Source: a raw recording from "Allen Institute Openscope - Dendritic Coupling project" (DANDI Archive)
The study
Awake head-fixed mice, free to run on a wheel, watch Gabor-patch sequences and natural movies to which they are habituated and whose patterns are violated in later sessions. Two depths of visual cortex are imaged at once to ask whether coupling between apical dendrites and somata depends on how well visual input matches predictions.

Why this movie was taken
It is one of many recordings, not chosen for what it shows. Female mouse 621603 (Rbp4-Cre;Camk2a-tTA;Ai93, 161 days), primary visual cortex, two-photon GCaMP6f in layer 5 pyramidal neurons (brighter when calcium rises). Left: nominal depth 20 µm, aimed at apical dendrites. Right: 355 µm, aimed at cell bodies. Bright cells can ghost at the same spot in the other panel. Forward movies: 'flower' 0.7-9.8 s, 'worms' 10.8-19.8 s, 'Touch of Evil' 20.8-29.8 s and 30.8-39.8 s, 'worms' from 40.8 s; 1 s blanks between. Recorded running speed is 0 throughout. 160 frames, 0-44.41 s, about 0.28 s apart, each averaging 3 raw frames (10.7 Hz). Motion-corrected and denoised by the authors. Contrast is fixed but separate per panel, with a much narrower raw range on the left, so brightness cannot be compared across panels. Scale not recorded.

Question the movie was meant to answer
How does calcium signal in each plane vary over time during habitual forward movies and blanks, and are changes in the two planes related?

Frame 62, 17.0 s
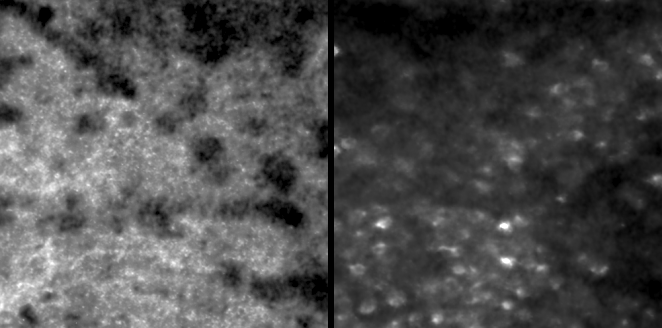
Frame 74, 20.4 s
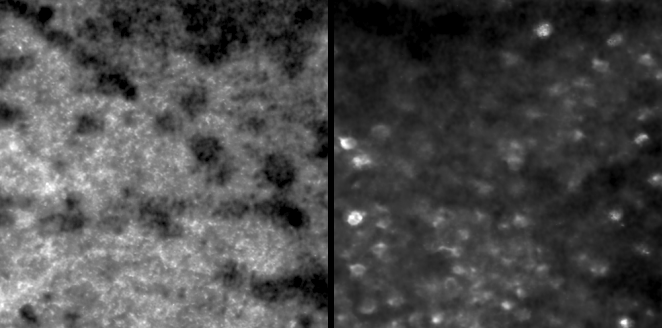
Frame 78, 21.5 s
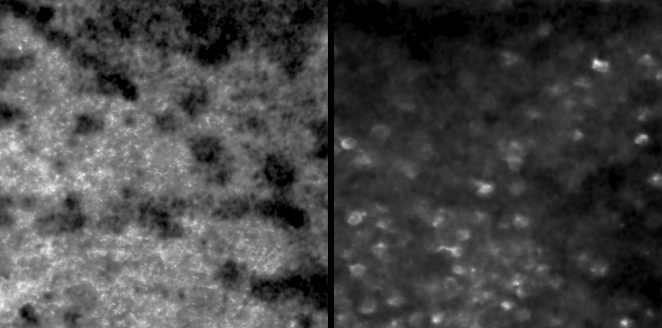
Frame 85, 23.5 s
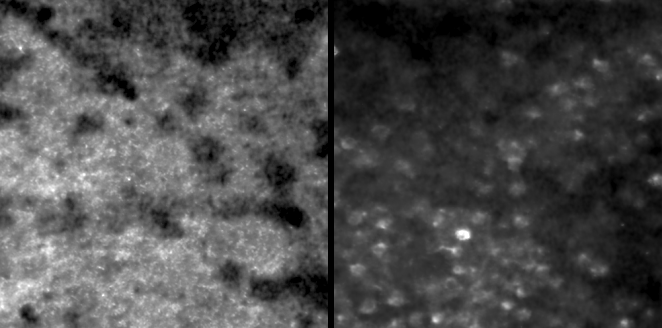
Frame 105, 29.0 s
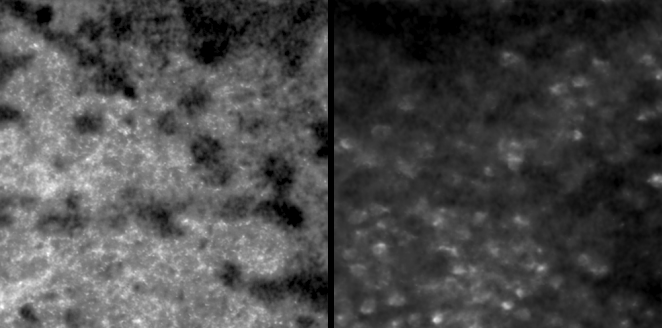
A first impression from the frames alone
The two failures of the onset sequence coincide with altered focal appearance, so missing cells may be unsampled rather than silent. Seen: a right-side vessel shadow becomes rounder and more separate from about 15-26 s, then partly regains its branched outline. From about 37 s another shadow, near the left, becomes thinner. In the deep plane the triangular soma turns ring-like, the rounded end of the curved profile is no longer evident after about 37 s, and one left onset-group soma loses even its faint resting outline. The onset group fails in the first 'Touch of Evil' (from 20.8 s) and the second 'worms' (from 40.8 s), both inside these altered periods, while a ring-shaped soma is prominent in both. Inference: axial displacement, rather than state or expectation, could explain some of the apparent gating. This weakens my notes' claim that the curved cell was silent in the second 'worms'. Persistence of the 4.6 s soma shows the field was not wholly changed.

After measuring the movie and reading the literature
Missing cells were probably silent, not out of focus
In this one mouse visual cortex recording most cells that fired around the start of three film clips stayed silent at two others, and the apparent focus changes that might have explained this look mainly like smoothed camera noise and light leaking from bright cells in the other plane, although a small focus shift late in the recording cannot be excluded.

The direct test, comparison with a z-stack, cannot be run here, so depth is judged only through proxies.

The worry is reasonable: if the plane slipped, layer 5 cells that seem silent may not have been sampled. The failures are real. Of 14 somata chosen only because they rose at two or more of the onsets at 0.7, 10.8 and 30.8 s, 11 were silent at 20.8 s, 14 at 40.8 s and 11 at both; other choices of three onsets gave 0-3. Three of 14 did respond at 20.8 s. Elsewhere in the field other cells were active.

The visible signs of altered focus are mostly explained. The tuft-plane display spans only 56 raw units, so noise is visible, and the authors' denoising spreads it over 48-60 raw frames in every usable denoised movie, but not in the non-denoised one. Averaging three raw frames or excerpting cannot make changes of that length; the denoising can. Vessel edges therefore redraw every five seconds or so. The right shadow is typical of all tiles and control vessels vary as much. The left shadow changes only at 36-40 s, over a bright deep soma whose time course it follows (r=0.85): crosstalk. It is normal again at 40-44 s, when the second failure occurs. Triangular and curved cells remain visible late; why their appearance varies is inferred, not tested.

For the first failure the evidence against a depth shift is good. The tuft image at 15-26 s matches unaltered times as well as they match each other, where a 10% admixture of another session would have shown, and onset cells' resting signal does not differ between 22-26 and 26-29 s (p=0.43).

For the second it is weaker. After 42 s, 6 of 14 onset cells had resting signal below 80% of earlier, and the group dip is 13% against 1.5% in others (p=0.04, uncorrected). Image correlation also dips by 0.006-0.008, and the deep-plane test is insensitive. Still, 8 of 14 were silent with resting signal at 80% or more, the dimmest kept 61% while transients vanished, and one onset cell fired strongly at 36-40.5 s. A depth shift could add to this failure but is unlikely to make it.

So most missing cells were probably silent, in this one movie. Why is untested; V1 movie responses are known to vary between trials (PMC8397750). The record warns of crosstalk and denoising, and no paper on the dataset was found. The nearest opened paper, PMC7318612, uses vessels as a depth gauge with a proper dye and reference volume.

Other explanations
1. Slow axial shift hides the cells (the finding's reading). First failure about 4%; as a partial contributor at the second about 12%. For: 6 of 14 cells dimmer after 42 s, dip 13% with p=0.04, correlation dips 0.006-0.008. Against: flat correlation with lag, left shadow normal at 40-44 s, 8 of 14 silent with resting signal kept, and even the dimmest cell kept 61% while its transient was -2%.
2. Brief axial jerk at the two onsets: about 3%. Against: other cells bright, shift at most 0.2 px. The ~5 s denoiser window makes this test weak.
3. Resting signal falls because those cells were recently inactive: plausible. For: onset cells run 24-26% above reference just after successes and relax within seconds. At 22-26 against 26-29 s there is no difference (0.983, p=0.43); untested for the late dip.
4. Bright neighbour alters the local background of (208,46): plausible; (222,50) is bright at 37-40 s.
5. Selection effect: largely excluded; 11 of 14 against 0-3 for other onset triples.

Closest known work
Nearest opened: PMC7318612 (opened, passages): z-motion produces false activity changes in V1 boutons, estimated from dye-filled vessels. Same: vessel outlines as a depth gauge. Differs: separate vessel dye, reference volume, running mice, sub-micron boutons; here a still mouse and somata. Left as new: nothing biological, only that in this movie the vessel-outline changes are mostly processing noise and crosstalk.
PMC10192216 (opened, passages): related OpenScope dataset; window presses on the brain to reduce Z-drift. Differs: earlier data, one plane per mouse.
PMC10860604 (opened, passages): same programme, Gabor violations; repeats the Z-drift precaution.
PMC8397750 (opened, passages): sparse V1 movie episodes with gain varying between trials and weeks. Same kind as absent onset responses; differs: L2/3, longer time scale, no onset sequence.
PMC9931589 (opened, passages): compares denoisers that use neighbouring frames; a lead for the smoothing, not a report of this artefact.

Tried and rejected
Unmasked frame correlation in the deep plane: dominated by activity, replaced by masked correlation. The 20-ROI group and its 15 strong members: circular, replaced by success-only selection. First baseline comparison (0.88 against 0.965, p=0.04): reference windows followed successes; redone in checks. Running session as axial positive control: stripes dominate. Another session's image, different day and tuft depth, as positive control: tile correlation 0.80 left and 0.91 right against about 0.95 within the movie; injection in a check, insensitive in the right plane below about 20%. Searches for the denoiser did not return the DeepInterpolation paper. Averaging 3 raw frames is short (0.28 s) and cannot make 5 s changes; the authors' denoising can.

